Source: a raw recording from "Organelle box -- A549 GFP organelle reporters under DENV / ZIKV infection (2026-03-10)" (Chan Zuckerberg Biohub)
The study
Live A549 human lung adenocarcinoma cells, each well carrying one GFP-tagged organelle marker (NPM1, H2BC21, ACTB, SLC3A2 or G3BP1), were imaged in 3D every 6 h on a spinning-disk confocal in two uninfected wells, one Dengue-infected and one Zika-infected. The collection allows organelles and cells to be compared with and without infection over time.

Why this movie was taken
It is one field of an uninfected control, well B2, for comparison with infected wells carrying the same marker. Left panel: GFP-H2BC21, marking chromatin, a maximum projection that may miss part of the cells' depth, shown with gamma 0.7 and fixed contrast; the brightest parts can saturate. Right panel: label-free phase of the same field, one plane, reconstructed from brightfield. Scale 0.353 µm per pixel. Four frames at 0, 6, 12 and 18 h after the first; filming began a few hours after virus was added to the infected wells. Cells can move, divide or detach unseen between frames. Bleaching, drift and focus were not corrected. Fields of one well may overlap. The field was not chosen for its content and may be uneventful.

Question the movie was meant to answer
Without virus, what do the nuclei, their chromatin and the cells look like over 18 h, and what, if anything, changes?

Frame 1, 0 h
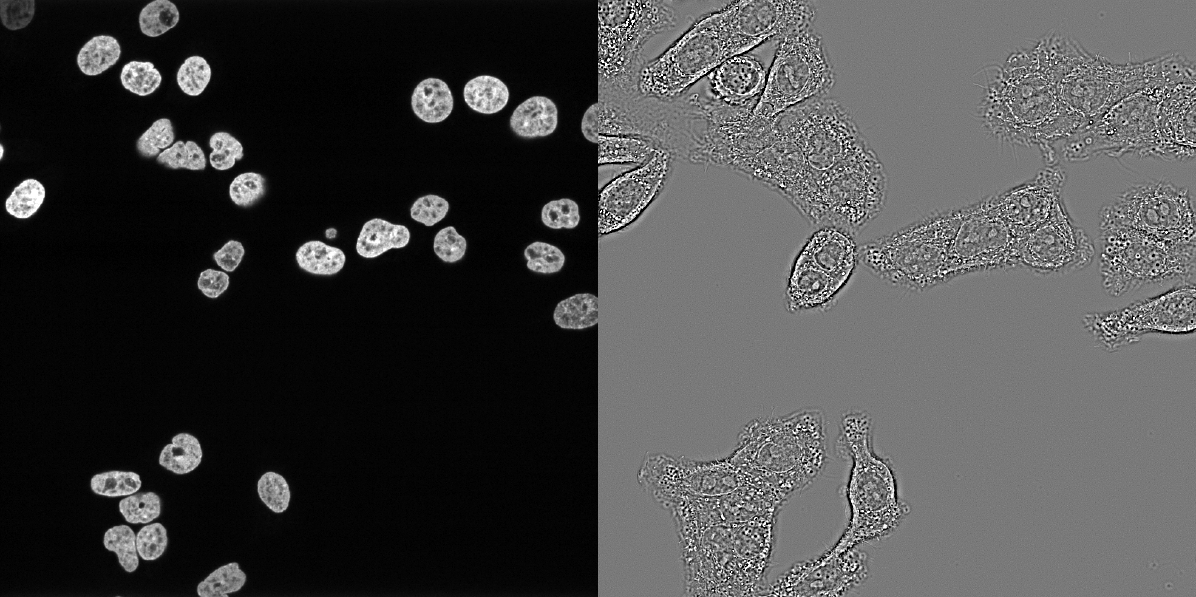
These A549 cells are lung carcinoma cells that grow as flat epithelial islands. H2BC21 is a core histone, an H2B built into nucleosomes, so the GFP signal follows chromatin: brighter where DNA is densely packed, dark where nucleoli exclude it. In a cycling cell, chromatin stays dispersed through interphase, condenses into chromosomes for about an hour of mitosis, then reopens in two daughters. With no virus in this well, the series tests how much nuclei and cells change through growth, movement and division alone; at 6 h spacing, most divisions will be known only from their products.

The population is now almost entirely in interphase. Nuclei have smooth outlines, mottled chromatin and dark nucleolar holes, and no metaphase plates or separating chromosome sets are visible. The cells are spread in islands with open substrate between them, so they have room to expand. One compact, phase-bright body holds two small neighbouring nuclei, probably recent daughters, though a binucleate cell would look similar. A rounded cell in the upper island has coarse, bright chromatin and may be nearing mitosis or simply poorly spread. Genome instability typical of cancer lines probably explains the lobed nuclei and the small separate chromatin body beside one nucleus, likely a micronucleus left by an earlier missegregation.

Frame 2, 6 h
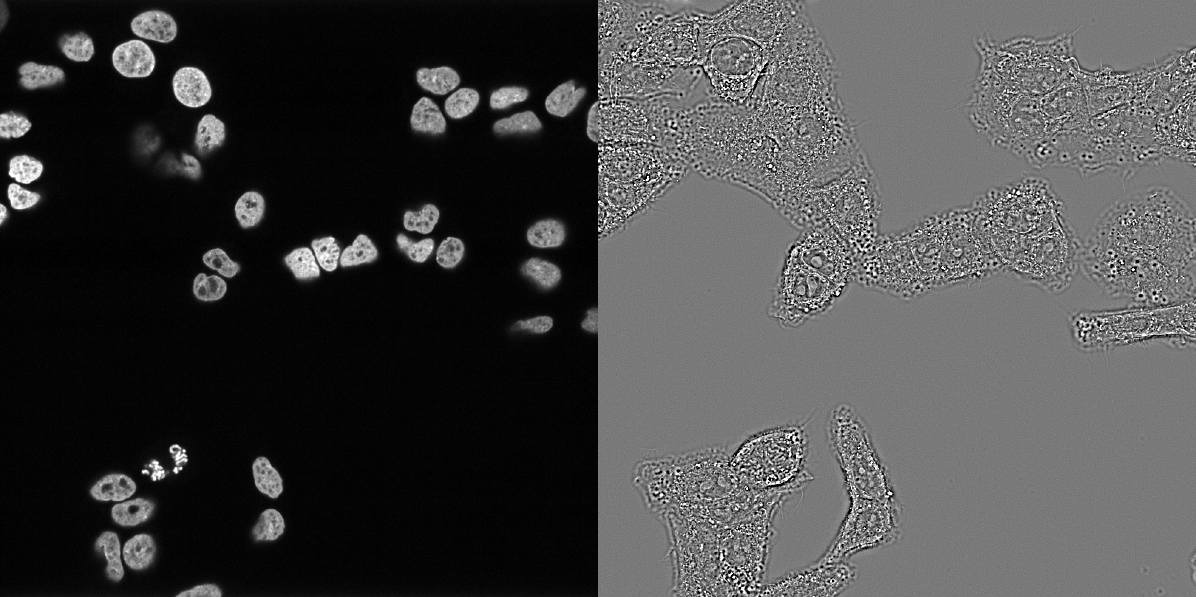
The uninfected population is dividing actively: nuclei rise from about 31 to 42 and many now sit in smaller neighbouring sets, as expected when cells pass through mitosis and reopen their chromatin in G1. In the upper-right group, three large nuclei have given way to six, each about 60% as large and carrying roughly half the GFP-histone signal, the pattern expected from three divisions. The central island has gone from four to six, and a bright nucleus below the upper island, at the field edge, has been replaced by two smaller ones. The isolated spindle-shaped cell's single nucleus is now two, with a border between them. Migration could add some cells.

In the lower island, a cell that had a lobed interphase nucleus has rounded up and holds two condensed chromatin sets about 9 µm apart. Rod- and loop-like chromosomes can be made out in them, so this is anaphase or early telophase rather than apoptotic fragmentation.

The rounded cell in the upper island still has a single, now larger and smoother nucleus, which weakens my suggestion that it was nearing mitosis. The compact pair stays together with no clear border, so it may be binucleate. The presumed micronucleus is no longer visible; its neighbours have probably divided, but its fate was not seen. Two dim, blurred nuclei probably lie outside the captured depth rather than losing histone.

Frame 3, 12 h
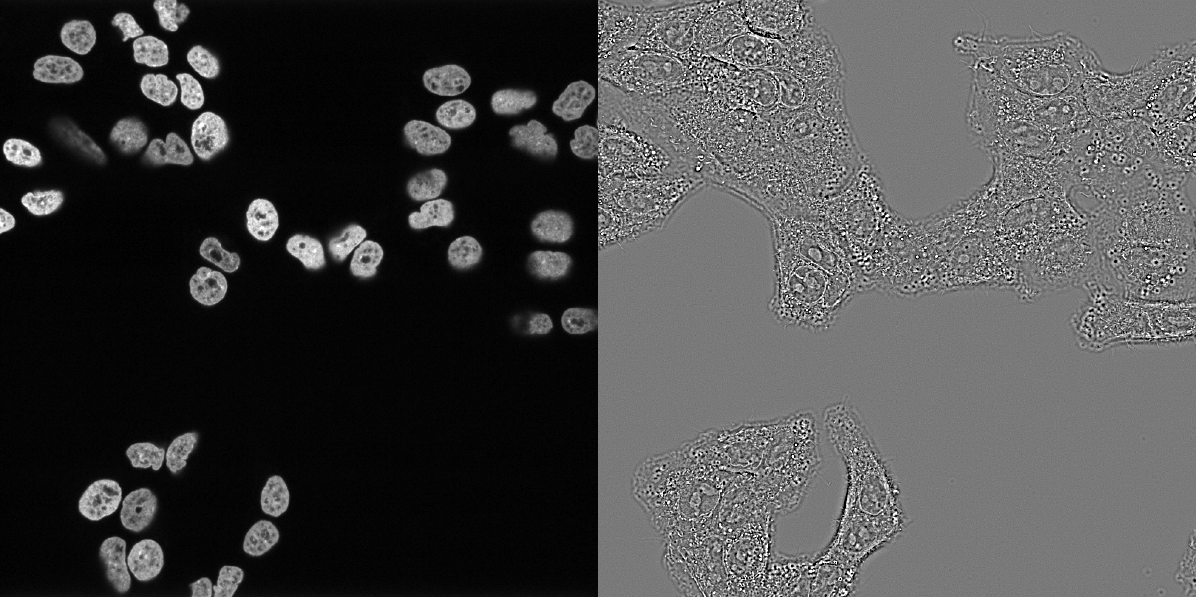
The mitosis in the lower island has finished. The two condensed chromosome sets are now two mottled interphase nuclei, and their rounded parent has been replaced by flat, spread cells. The daughters match in size (about 117 µm² each) and in total histone signal, so the chromatin seems to have been shared about evenly. In the upper island, three large round nuclei, one of them in the rounded cell, have given way to six of about two-thirds the size, each with a little over half the signal. The rounded cell and two neighbours therefore probably all divided unseen, although other cells may have moved in. No condensed chromosomes are visible now. The six upper-right nuclei, probably born before 6 h, have grown from about 125 to 155 µm² on average, as G1 nuclei do when they import protein and open their chromatin.

The cells are also spreading: the central and upper-right islands have joined across formerly open substrate, probably by lamellipodial crawling together with growth. The compact pair remains together, with enlarged nuclei, so binucleate or slow-separating sisters both still fit. In the upper island, formerly blurred nuclei now have sharper outlines, one deeply cleft, supporting depth rather than histone loss.

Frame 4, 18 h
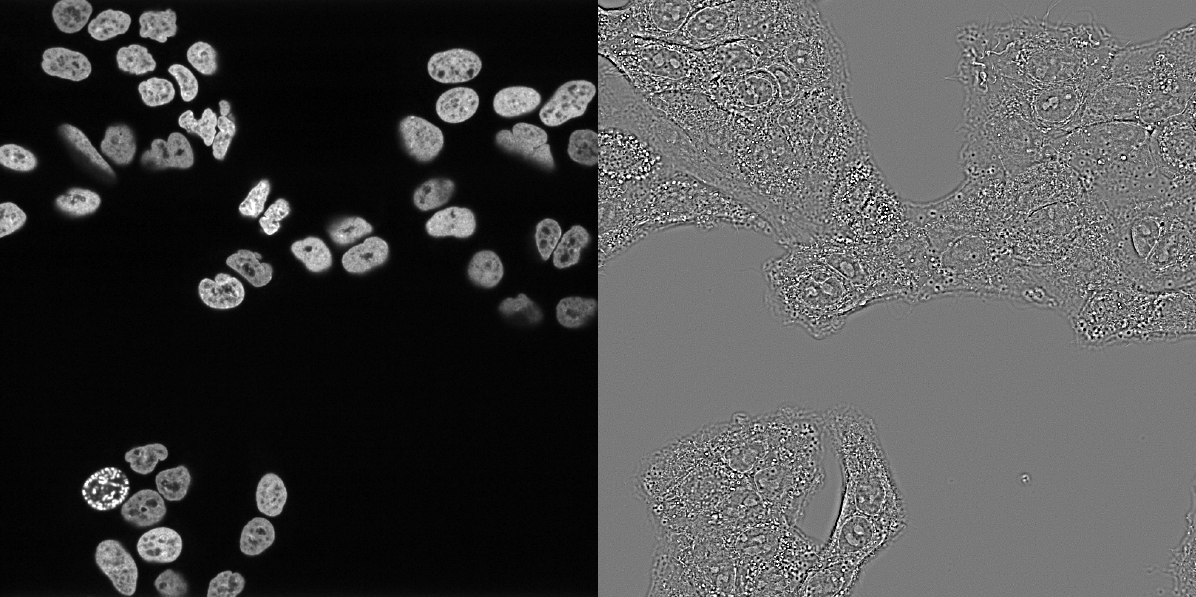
The uninfected cells are still entering and leaving mitosis at 18 h, but fewer divisions fall in this interval: nuclei go only from about 45 to 47, against a rise of about 11 in the first six hours. In the lower island, a nucleus with coarsely mottled interphase chromatin at 12 h has packed its H2BC21 into many bright clumps with dark gaps, many along its rim. Its round, full-sized outline (about 215 µm²) and still-flat cell fit prophase, when condensin compacts chromosomes before the envelope breaks down. Early apoptotic condensation is less likely, as the nucleus has neither shrunk nor fragmented.

Near the central bridge, one large nucleus has given way to two small, bright, irregular neighbours, probably daughters in early G1 whose chromatin is not yet fully reopened. Another pair replaces a large nucleus at the edge of the upper island; these nuclei are deeply lobed, with a small chromatin bud or micronucleus beside them, which may reflect a faulty division.

Most other nuclei are growing in interphase. The six upper-right nuclei now average about 200 µm², back to the size of the three present at 0 h, and one lobed nucleus has smoothed out. The lower cells have roughly halved the gap between them, so spreading continues, without widespread chromatin collapse or cell loss.

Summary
GFP-H2BC21 follows chromatin, which stays dispersed through interphase, condenses for mitosis and reopens in the daughters. These uninfected A549 cells kept cycling and spreading for 18 h. At 0 h, nearly all nuclei were in interphase, in separate islands. By 6 h, three upper-right nuclei had been replaced by six with about half the histone signal each, the isolated spindle-shaped cell held two nuclei, and a rounded cell in the lower island held two separating sets of condensed chromosomes. By 12 h, two equal interphase nuclei in flat cells had replaced these sets, and three large nuclei in the upper island had become six. At 18 h, small irregular pairs near the central bridge and upper island were probably new daughters, while one lower nucleus appeared to be in prophase. Visible nuclei rose from about 31 to 42, 45 and 47, a rough count that also includes cells crossing the field edge. Daughters then grew: the upper-right nuclei went from about 125 to 200 µm² between 6 and 18 h. The central and upper-right islands joined by 12 h, and cell cover rose from roughly 40 to 54% of the field, so proliferation and spreading together filled part of the open substrate.

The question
The movie answers this partly. Without virus, most nuclei keep smooth or lobed outlines, mottled chromatin and dark nucleolar holes in every frame. Changes are mainly those of growth: more nuclei, temporary condensation (6 and 18 h), reopening (6 to 12 h), regrowth of daughter nuclei, and cells spreading into continuous sheets (12 and 18 h). The rise in nuclei is steepest in the first interval, but three other uninfected fields rise without so marked an early burst, so this is probably local timing rather than a slowing of the cycle. No widespread chromatin collapse, nuclear fragmentation or cell loss is visible. Lobed nuclei, small extra chromatin bodies and isolated bright, clumped chromatin therefore occur without infection, and strongly lobed nuclei appear in another uninfected field too; alone, they should not be read as viral effects. Six-hour gaps hide most divisions and any brief deaths, focus depth alters brightness, and one field cannot give normal rates or show how infected cells differ.

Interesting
1. The compact cell's two nuclei stay neighbours for 18 h while growing from about 100 µm² each to about 150 and 180, and one becomes deeply indented. This could be a binucleate cell after failed cytokinesis, or sisters that separate slowly. I am confident of the persistence, but not of the cause. A membrane marker, imaging every few minutes and DNA-content measurement would decide.

2. The micronucleus-like body beside a central nucleus at 0 h is absent by 6 h, when that island has more nuclei. Its chromatin may have rejoined a daughter nucleus during mitosis, or it may have ruptured, been degraded or left the captured depth. In etoposide-treated HeLa cells only a minority of micronuclei rejoined the main nucleus at mitosis [PMC7502055]. My confidence is low. Frequent full-depth imaging with lamin and cGAS markers would test this.

3. Some new nuclei are strongly lobed while others are smooth. One daughter of the 6 h division is still lobed at 18 h, and the pair at the upper island's edge is deeply lobed with a small bud or micronucleus, whereas the spindle-shaped cell's two nuclei become smooth ovals. Lagging chromosomes or bridges, which can leave micronuclei [PMC2851613], faulty envelope reassembly or crowding could explain it. The 6 h division's daughters carry nearly equal histone signal, which argues against a grossly uneven split there. The shape difference is clear, but ancestry is inferred. Lineage tracking with lamin and centromere labels would separate these causes.

